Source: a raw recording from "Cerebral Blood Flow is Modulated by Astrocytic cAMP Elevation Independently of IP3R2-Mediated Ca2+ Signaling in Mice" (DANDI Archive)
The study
The authors ask whether raising cAMP in mouse cortical astrocytes changes blood vessel diameter, and whether that needs calcium release through IP3R2. In test mice, astrocytes express bPAC, a bacterial enzyme that makes cAMP under blue light.

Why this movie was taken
It is one of many recordings, not chosen for what it shows, and may be uneventful. It is from the comparison group for the bPAC mice: a male C57BL/6j control, about 10 weeks old, under ketamine-xylazine; the exact control construct is not stated. Somatosensory cortex is viewed from above with a one-photon macroscope. A red calcium indicator in astrocytes brightens as calcium rises; vessels are dark and single cells are not resolved. Left: fluorescence (fixed contrast, gamma 0.7). Right: smoothed change from the first 14 s, black -20%, mid-grey none, white +20%. Blue light is on from 14.2 to 15.2 s; the even flash then is light leaking into the camera. The clip runs 0 to 89.4 s, 0.6 s per frame (three 5 Hz raw frames averaged), an excerpt of raw frames 255-704 of 1600. Bleaching and motion are uncorrected; blood volume, movement and bleaching also change brightness. Scale not recorded; the picture may be rotated or mirrored.

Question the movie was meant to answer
In a control mouse, does brightness over the cortex or vessels change after the blue pulse, and if so when and where?

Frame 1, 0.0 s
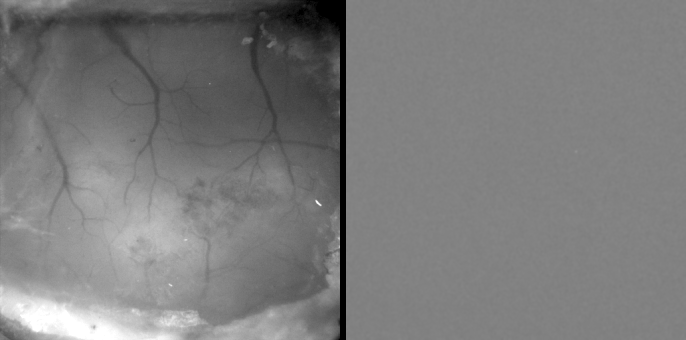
Astrocytes fill this somatosensory cortex, their fine processes reaching synapses and their endfeet wrapping vessels, so they can link neuronal activity to blood flow. Their calcium typically rises when transmitters such as noradrenaline drive IP3 production and IP3R2 releases calcium from the endoplasmic reticulum. The indicator reports this as pooled light from many cells, while haemoglobin makes the blood-filled vessels dark. Several branching surface trunks thicken toward a broad channel along one edge, probably veins draining into a dural sinus; thinner branches may include arterioles, but one frame cannot separate them. The uneven glow across the cortex probably reflects differences in indicator expression, illumination and overlying tissue, not calcium alone.

In test mice, blue light makes bPAC produce cAMP in astrocytes. This control asks what the pulse does without that step, assuming its unstated construct lacks bPAC: light could still warm tissue or, as known for some red indicators, alter the indicator itself.

The cortex is now in its pre-stimulus state under ketamine-xylazine, which is known to suppress astrocyte calcium activity. The change map is almost uniformly neutral, so no regional calcium or blood-volume departure from the baseline average stands out, although a single frame cannot show stability.

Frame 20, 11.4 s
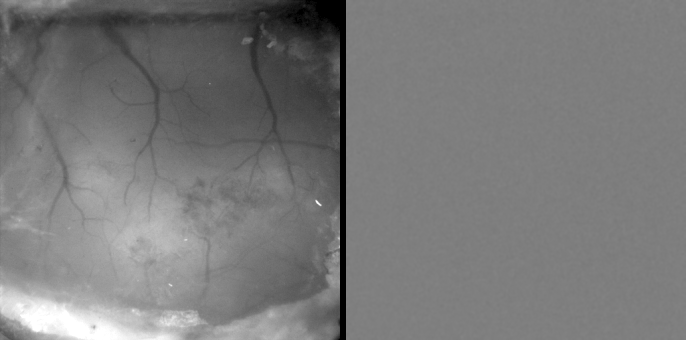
The astrocyte network stays at rest through these 11 s before the pulse. The change map remains near neutral over parenchyma and vessels alike, with no patch brightening, no spreading wave and no brightness change that follows the vessel branches. The cortex loses only about 0.6%, roughly 0.06% per second, and the tissue at the rim loses about a third of that. A steady loss where the indicator glows fits bleaching better than a fall in astrocyte calcium.

This supplies the stability the first frame could not show. Arousal-driven noradrenaline release is known to raise calcium across many cortical astrocytes within seconds, and nothing like that appears here, as expected under ketamine-xylazine. Brief calcium events in single cells or endfeet could still be occurring, because pooled one-photon light would average them away.

The surface vessels keep their paths and apparent widths, so no large dilation or constriction is under way. Only the presumed sinus is slightly restless: part of its dark channel brightens by about 0.3% relative to the cortex near 7 s and darkens by as much near 10-11 s, probably as its blood content varies. Any sizeable regional change after the pulse can therefore be judged against a nearly quiet baseline.

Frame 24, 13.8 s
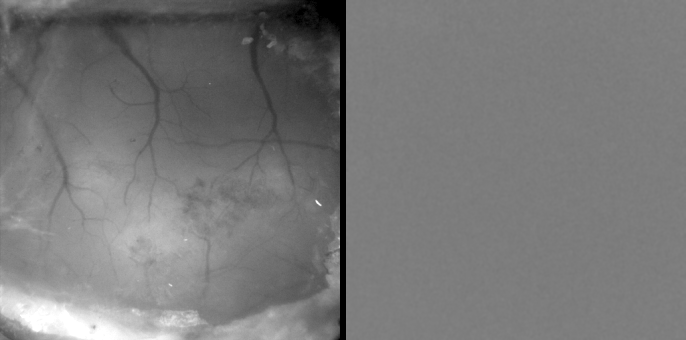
The astrocytes and surface vessels did not visibly change in these last 2.4 s before the blue pulse: the change map stays near neutral over parenchyma and vessel branches alike, and the trunks keep their paths and apparent widths. The cortex therefore enters the stimulus with no regional calcium rise or large vascular response already under way, so a later regional change would be unlikely to be the tail of an earlier event.

The baseline's limit is that the map compares each frame with the average of this same quiet period, so near-neutral values show steadiness, not low calcium. Resting astrocyte calcium could sit at any constant level and look the same. Any slight, even dimming is no larger than the flicker between neighbouring frames here, so this interval adds no support for the bleaching suggested earlier.

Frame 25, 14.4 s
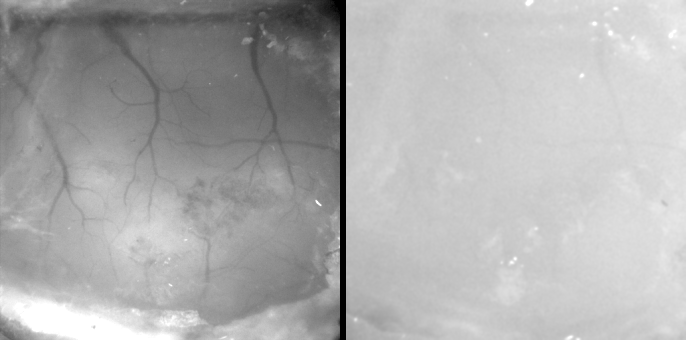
The blue pulse has now reached the cortex, but its light masks whatever the astrocytes are doing. The whole field steps up by roughly 10-15% within one frame, over parenchyma, vessels and surrounding tissue together, which fits light leak. Astrocyte calcium release would be expected to vary with cell activity and indicator expression, and to build over a second or more, although a small rise could be hidden beneath the flash.

Blood probably explains why several surface vessels brighten slightly less than the parenchyma: haemoglobin strongly absorbs blue light, so less of it, or of any tissue fluorescence it excites, returns from a vessel. This faint vessel pattern therefore need not mean dilation, and the trunks keep their paths and apparent widths. The scattered bright spots are probably reflective or autofluorescent material, not active astrocytes. Whether the light affects the indicator or the tissue can be judged only once the pulse ends.

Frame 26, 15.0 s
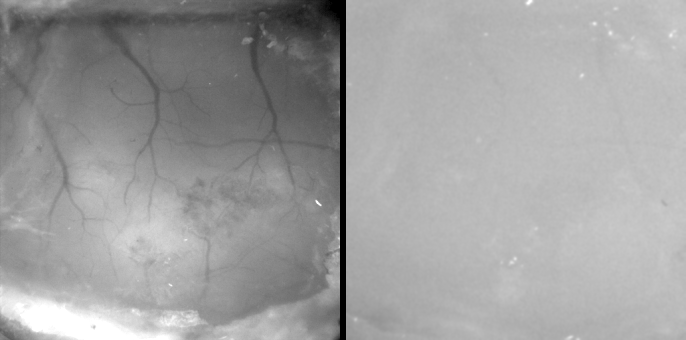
The blue pulse ends during this interval, and the astrocytes' indicator glow falls less than the flash does. The field-wide increase drops from roughly 13% to about 9% over parenchyma, vessels and surrounding tissue, because this 0.6 s frame mixes lit and dark moments. The fall is not equal everywhere: the rim keeps about two thirds of its flash, as two lit moments in three would give, while the central cortex keeps nearly four fifths. An extra brightness of roughly 1% or more therefore sits over the cortex beneath the leak. It could be a direct effect of blue light on the red indicator, known for some of these proteins, or a small astrocyte calcium rise; one mixed frame cannot tell.

The faint vessel pattern and the bright spots fade along with the flash. That supports the earlier reading that blood absorbs the blue light and the spots reflect it or autofluoresce; a dilation would not be expected to track the light this closely. The trunks keep their paths and apparent widths, although vascular responses usually take a second or more to develop. The first fully dark frames will be the real test.

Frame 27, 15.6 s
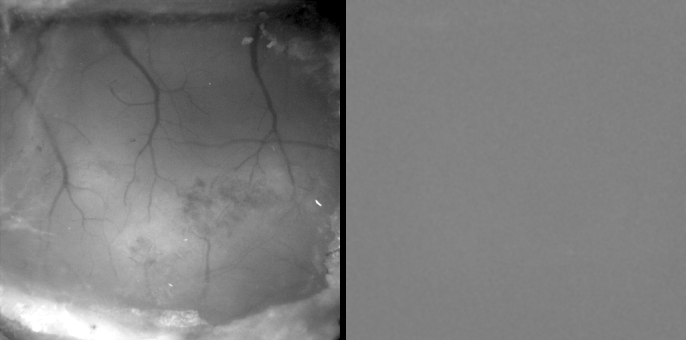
The astrocytes emerge from the pulse with their indicator still slightly brighter than before. In this first frame clear of the flash most of the increase has collapsed, which confirms that leaked light made the large step. About 1% remains over the central cortex, 0.6% nearer the sinus and only 0.2% over the rim. This remnant does not share the spread of the flash, so it is not leftover leak.

The likeliest source is the indicator itself. Blue light is known to brighten mApple-based red calcium indicators without any calcium rise; purified R-GECO1 loses half of that gain in about 0.6-0.9 s [PMC3586699]. The indicator here is not named, so a small, brief calcium rise remains possible, but astrocyte calcium typically builds and fades over several seconds and would look patchier than this smooth glow.

The flash's vessel pattern and bright spots vanish, and the trunks keep their paths and apparent widths, so there is no sign of dilation. Slower responses remain open, because astrocyte calcium and vessel diameter can take seconds to change.

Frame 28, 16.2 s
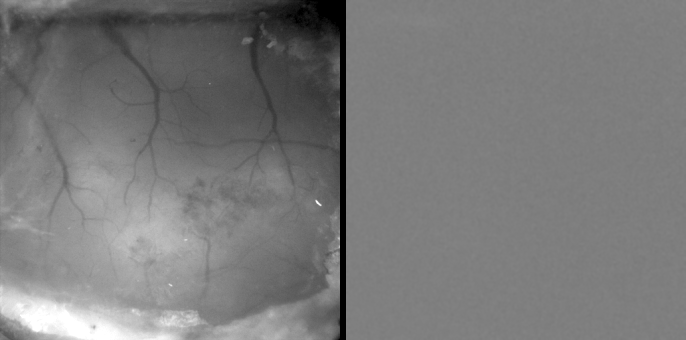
The astrocytes' indicator is fading back toward its earlier brightness about one second after the blue light went off. The extra glow over the central cortex has halved within 0.6 s, from roughly 1% to 0.5%, and elsewhere it is at or below about 0.2%. So quick and smooth a loss is expected of a blue-light effect on the indicator wearing off; astrocyte calcium usually falls more slowly. The map otherwise looks near neutral over parenchyma and vessel branches alike, and the trunks keep their paths and apparent widths.

A large, fast calcium release triggered by light or heat is therefore unlikely, since responding astrocytes would probably still be bright and patchy. This frame says less about slower routes: astrocyte calcium can take several seconds to build, and arterioles often reach peak dilation only after that. A delayed response therefore remains possible, as do small events in single cells or endfeet that pooled light would hide.

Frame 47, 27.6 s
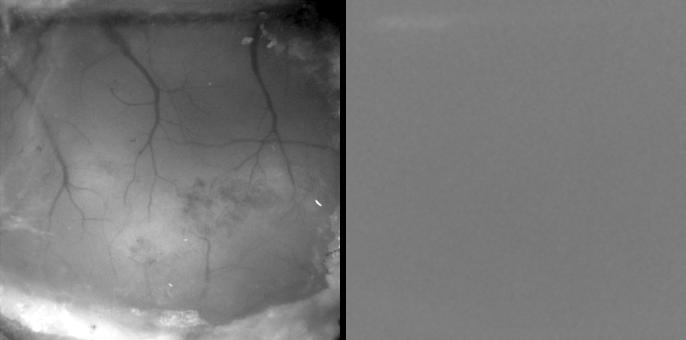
The astrocytes still show no regional calcium rise 12 s after the pulse, long enough for many slower responses to have begun. The brief glow over the central cortex is gone by about 17.4 s, roughly two seconds after the light, as expected if it came from the indicator.

A narrow band about 1-1.5% brighter than baseline then emerges within the dark channel of the presumed dural sinus, between two joining trunks. It is faint and wavering around 20-21 s, absent near 23 s, then clearer from 25 s. The band fills the channel and not one edge alone, so it probably reflects less absorbing blood there. Astrocyte calcium is a less likely source because the neighbouring cortex does not brighten. The halting onset, and the small wavering of this channel before the pulse, tie it poorly to the light.

The parenchyma dims to roughly 1% below baseline, slightly more toward the central cortex, at about the pace it had before the pulse. That continuity favours bleaching, although slow blood-volume changes could contribute. The branching vessels keep their apparent widths and leave no matching pattern, so no widespread dilation or constriction is evident.

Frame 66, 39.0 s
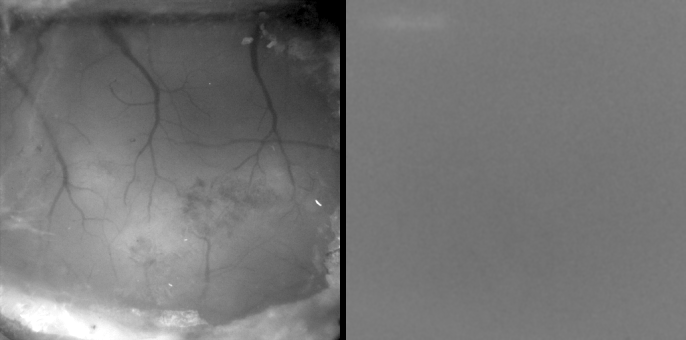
The astrocytes still show no regional calcium rise 24 s after the pulse, which now covers most of the time a delayed, light-triggered response would be expected to need. The parenchyma instead keeps dimming slowly, from roughly 1% to nearer 1.5-2% below baseline, most in the central cortex and without following the vessels. Bleaching is the best candidate: it would be strongest where excitation is brightest, and the loss runs at much the same pace as in the baseline before the light. A gradual increase in capillary blood volume or a small fall in resting calcium could add to it.

The sinus band persists but fluctuates. It nearly vanishes around 28-29 s, partly recovers, fades again near 32 s, holds at about 1-1.5% from 34 to 36.6 s and is weaker again by 38-39 s. This fits fluctuating blood content better than a progressive response to light. The channel and trunks lack paired bright and dark edges, which argues against a brain shift, and the trunks' apparent widths hold, so no widespread vascular response is visible.

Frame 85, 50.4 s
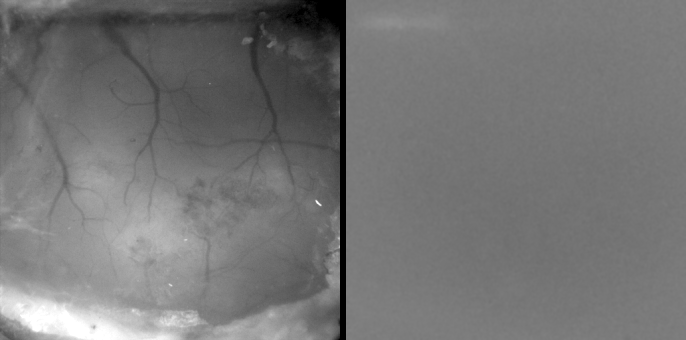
The astrocytes still show no regional calcium rise 35 s after the pulse, and the cortex has changed little since 39 s. The parenchyma stays roughly 1.5-2% below baseline, dimmest centrally, with no patch, spreading front or vessel-shaped pattern within it. Any further loss over these 11 s is no larger than the frame-to-frame flicker.

Steady bleaching would be expected to keep lowering the signal, so this near-levelling makes it a less complete explanation. Bleaching that slows with time, or a small change in blood volume offsetting it, would still fit. Pooled brightness alone cannot separate these from a slight change in resting calcium.

The sinus band weakens around 44-47 s and returns to about 1.5% by 50.4 s, in the same place. This repeated waxing and waning further favours fluctuating blood content over a light-triggered response. The trunks keep their apparent widths, so no widespread vascular response is visible.

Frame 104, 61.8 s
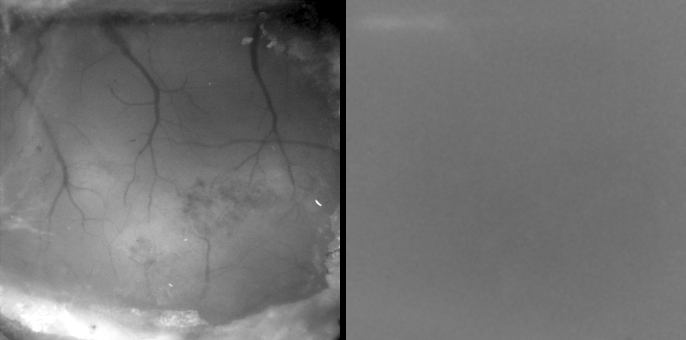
The astrocytes still show no regional calcium rise 47 s after the pulse, but the parenchyma has resumed its slow dimming, falling from roughly 1.5-2% to nearly 3% below baseline in the central cortex. Most of this loss comes by about 58 s. It remains broad, deepest in the central cortex and unrelated to the smaller vessel branches.

The levelling near 50 s was therefore only a pause, and counts less against bleaching than I suggested. Bleaching alone should fall smoothly, however, so slow swings in capillary blood volume probably overlie it. A gentle fall in resting astrocyte calcium remains possible, but its late, gradual course gives little reason to link it to the light.

The sinus band now persists at about 1-1.5% without its earlier fading, perhaps because blood content there has settled. The end of the adjoining trunk nearest the sinus dims about 0.2% less than the cortex beside it through most of this interval. That is too faint to call a narrowing, and may only mean that a blood vessel holds little indicator to bleach. The trunks otherwise keep their apparent widths.

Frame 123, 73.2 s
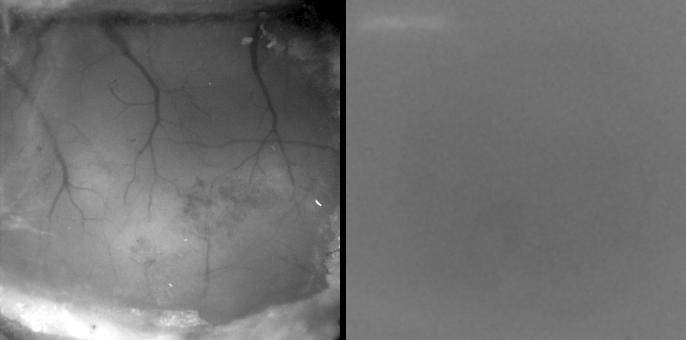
The astrocytes still show no regional calcium rise 58 s after the pulse, and the cortex has changed little since 61.8 s. The parenchyma dims slightly further, to roughly 3.5% below baseline in the central cortex, mostly by about 67 s; later differences are no larger than flicker. The loss is still broad, smooth and indifferent to the smaller vessel branches, so bleaching with slow capillary blood-volume swings on top remains the likeliest reading. A slight fall in resting calcium cannot be excluded.

The sinus band stays at about 1-1.5% throughout while its surroundings dim, so it stands out more against them. Having held for some 20 s, it now looks more like a lasting local change than the fluctuation I favoured earlier. The dark channel has become shallower without shifting sideways, which fits a sustained fall in its blood content better than a movement of the brain against it. The trace along the adjoining trunk strengthens slightly, to about 0.3% relative to the cortex beside it. The trunks keep their apparent widths, giving no sign of widespread dilation or constriction.

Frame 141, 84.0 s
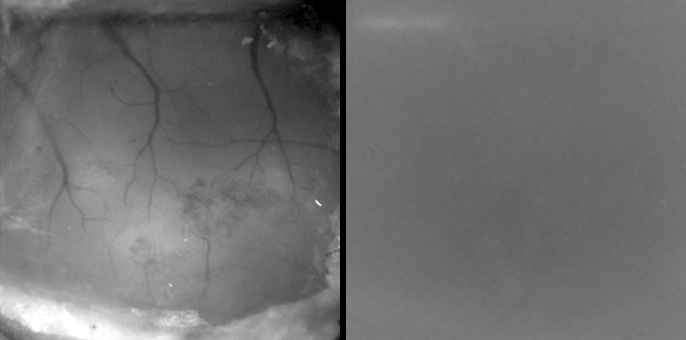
The astrocytes still show no regional calcium rise almost 69 s after the pulse. The parenchyma loses a little more by about 77 s and then holds, at roughly 3-4% below baseline and deepest in the central cortex. No patch, front or branching vessel pattern grows within it. Such slow, broad dimming still fits bleaching with small blood-volume swings better than a delayed effect of the light, although a slight fall in resting calcium would look the same.

The sinus band persists at about 1-1.5%, varying by only about 0.2%, which supports a lasting local change over renewed fluctuation. The end of the adjoining trunk nearest the sinus stays about 0.3% less dimmed than the cortex beside it. Reduced blood content could link the two, but so could the small amount of indicator over a vein; the trace is too weak to show constriction, and the trunks keep their apparent widths.

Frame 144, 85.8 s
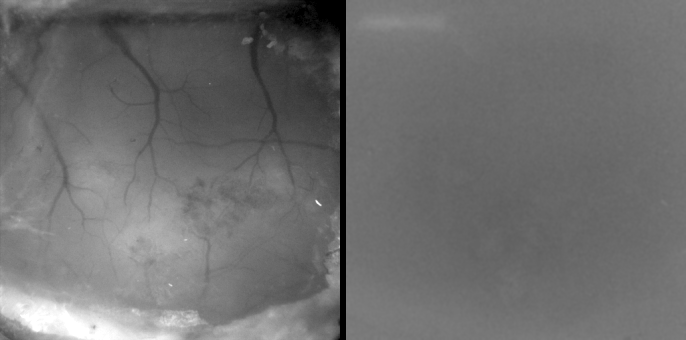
The cortex brightens briefly and broadly at 84.6-85.2 s, about 69 s after the pulse, and is back by 85.8 s. The rise is about 0.4%, slightly larger than any earlier flicker since the pulse, and reaches only about 0.1% over the tissue at the rim. A lamp flicker should lift everything by the same fraction, so this probably reflects a brief fall in blood volume or a small change of focus with a breath; it is too quick and too even for astrocyte calcium. No calcium patch or spreading front emerges, and nothing links it to the light.

The sinus shows the event unevenly: most of its channel brightens with the cortex by about 0.3-0.5%, while the far end of the bright band darkens by about 0.2%. Blood shifting along the channel could do this. The band itself is otherwise steady at about 1-1.5%. The parenchyma returns to roughly 3-4% below baseline, which does not help separate bleaching from slow blood-volume change or a slight fall in resting calcium. The trunks keep their apparent widths.

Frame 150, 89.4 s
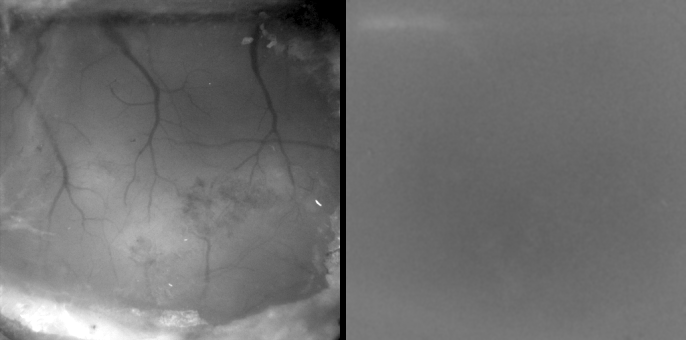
The astrocytes still show no regional calcium rise at the end of this clip, 74 s after the pulse. The parenchyma stays roughly 3-4% below baseline, deepest in the central cortex, with no change beyond flicker over these 3.6 s.

The sinus channel darkens by about 1% where a trunk joins it, from 87.6 to 88.8 s, while the far end of the bright band brightens by about 0.5%; both have eased by 89.4 s. Opposite changes along one channel, with the surrounding cortex still, suggest blood shifting within the sinus more than a loss of blood throughout it, although the event is too brief to decide. The band otherwise persists.

In this control, then, two changes were clearly timed to the blue pulse: the light leak, and a glow of about 1% over the central cortex that faded within roughly two seconds, probably the indicator's own response to blue light. The later dimming probably combines bleaching and blood-volume drift, though a slight calcium fall remains possible. The trunks kept their apparent widths, but small diameter changes and single-cell calcium events would escape this view.

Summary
Astrocytes contact synapses and wrap vessels. Transmitters such as noradrenaline are known to raise their calcium through IP3R2, and in test mice bPAC would add light-driven cAMP. This control presumably lacks that step. Its pooled astrocyte signal showed only a slow, steady fall of about 0.06% per second from 0 to 13.8 s, with no calcium event, as expected under ketamine-xylazine.

During the blue pulse (14.4-15.0 s) leaked light raised the field by roughly 9-15%. At 15.6 s a glow of about 1% remained over the central cortex; it halved by 16.2 s and was gone by about 17.4 s. It was probably the indicator's own response to blue light. No regional calcium rise followed.

The parenchyma kept dimming at about its earlier pace, to 1% at 27.6 s, 1.5-2% at 39-50 s and 3-4% by 84-89.4 s, deepest in the central cortex. Bleaching with slow blood-volume drift probably explains this, though a slight calcium fall is possible. From about 25 s a band roughly 1-1.5% brighter filled part of the presumed dural sinus, waxed and waned until about 48 s, then held, probably through reduced blood content. The surface trunks kept their apparent widths.

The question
Yes, but briefly. Brightness changes with the pulse as a flash over parenchyma, vessels and surrounding tissue (14.4-15.0 s), followed by a faint central glow for about two seconds. The glow is weak over the rim and does not follow the spread of the flash, so it is not leak. Some red indicators, those built on mApple, brighten under blue light without calcium, and purified R-GECO1 recovers with a half-life of 0.6-0.9 s [PMC3586699]. The indicator here is unnamed, so a tiny calcium rise cannot be excluded.

No branching vessel pattern or regional astrocyte signal follows within 74 s. The broad dimming began before the light. The sinus band (25 s onward) is not clearly timed to it: the channel wavered before the pulse, and two other recordings of this mouse lack the band.

The movie answers partly. It argues against a large calcium or trunk response, but small diameter changes, single-cell events and slight calcium falls would escape it. Light alone can dilate arterioles in mice without light-sensitive proteins [PMC5290324], and the thinnest arterioles could not be measured here.

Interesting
1. The short glow after the pulse matters for the bPAC mice, because the same effect would look like an immediate calcium rise. Another control mouse given 1 s of light shows it too, and here it is strongest where the later dimming is deepest, as expected if both come from the indicator. I am confident of the glow, moderately so of its cause. A calcium-insensitive version of the indicator, or graded pulses, would test it.

2. The sinus brightens locally while the cortex dims. Its dark channel becomes about 16% shallower without shifting, so a fall in blood content is likelier than movement; a change of focus remains possible. Brief opposite changes along it (87.6-88.8 s) suggest blood shifting within the channel. Respiration recording and haemoglobin reflectance imaging would test this.

3. The parenchymal dimming is uneven in time, pausing near 39-50 s before resuming, and the cortex brightens briefly by about 0.4% at 84.6-85.2 s. Slow and fast blood-volume changes may overlie bleaching; confidence is moderate. Light-off recordings and checking recovery after a dark interval would help separate these from falling calcium.

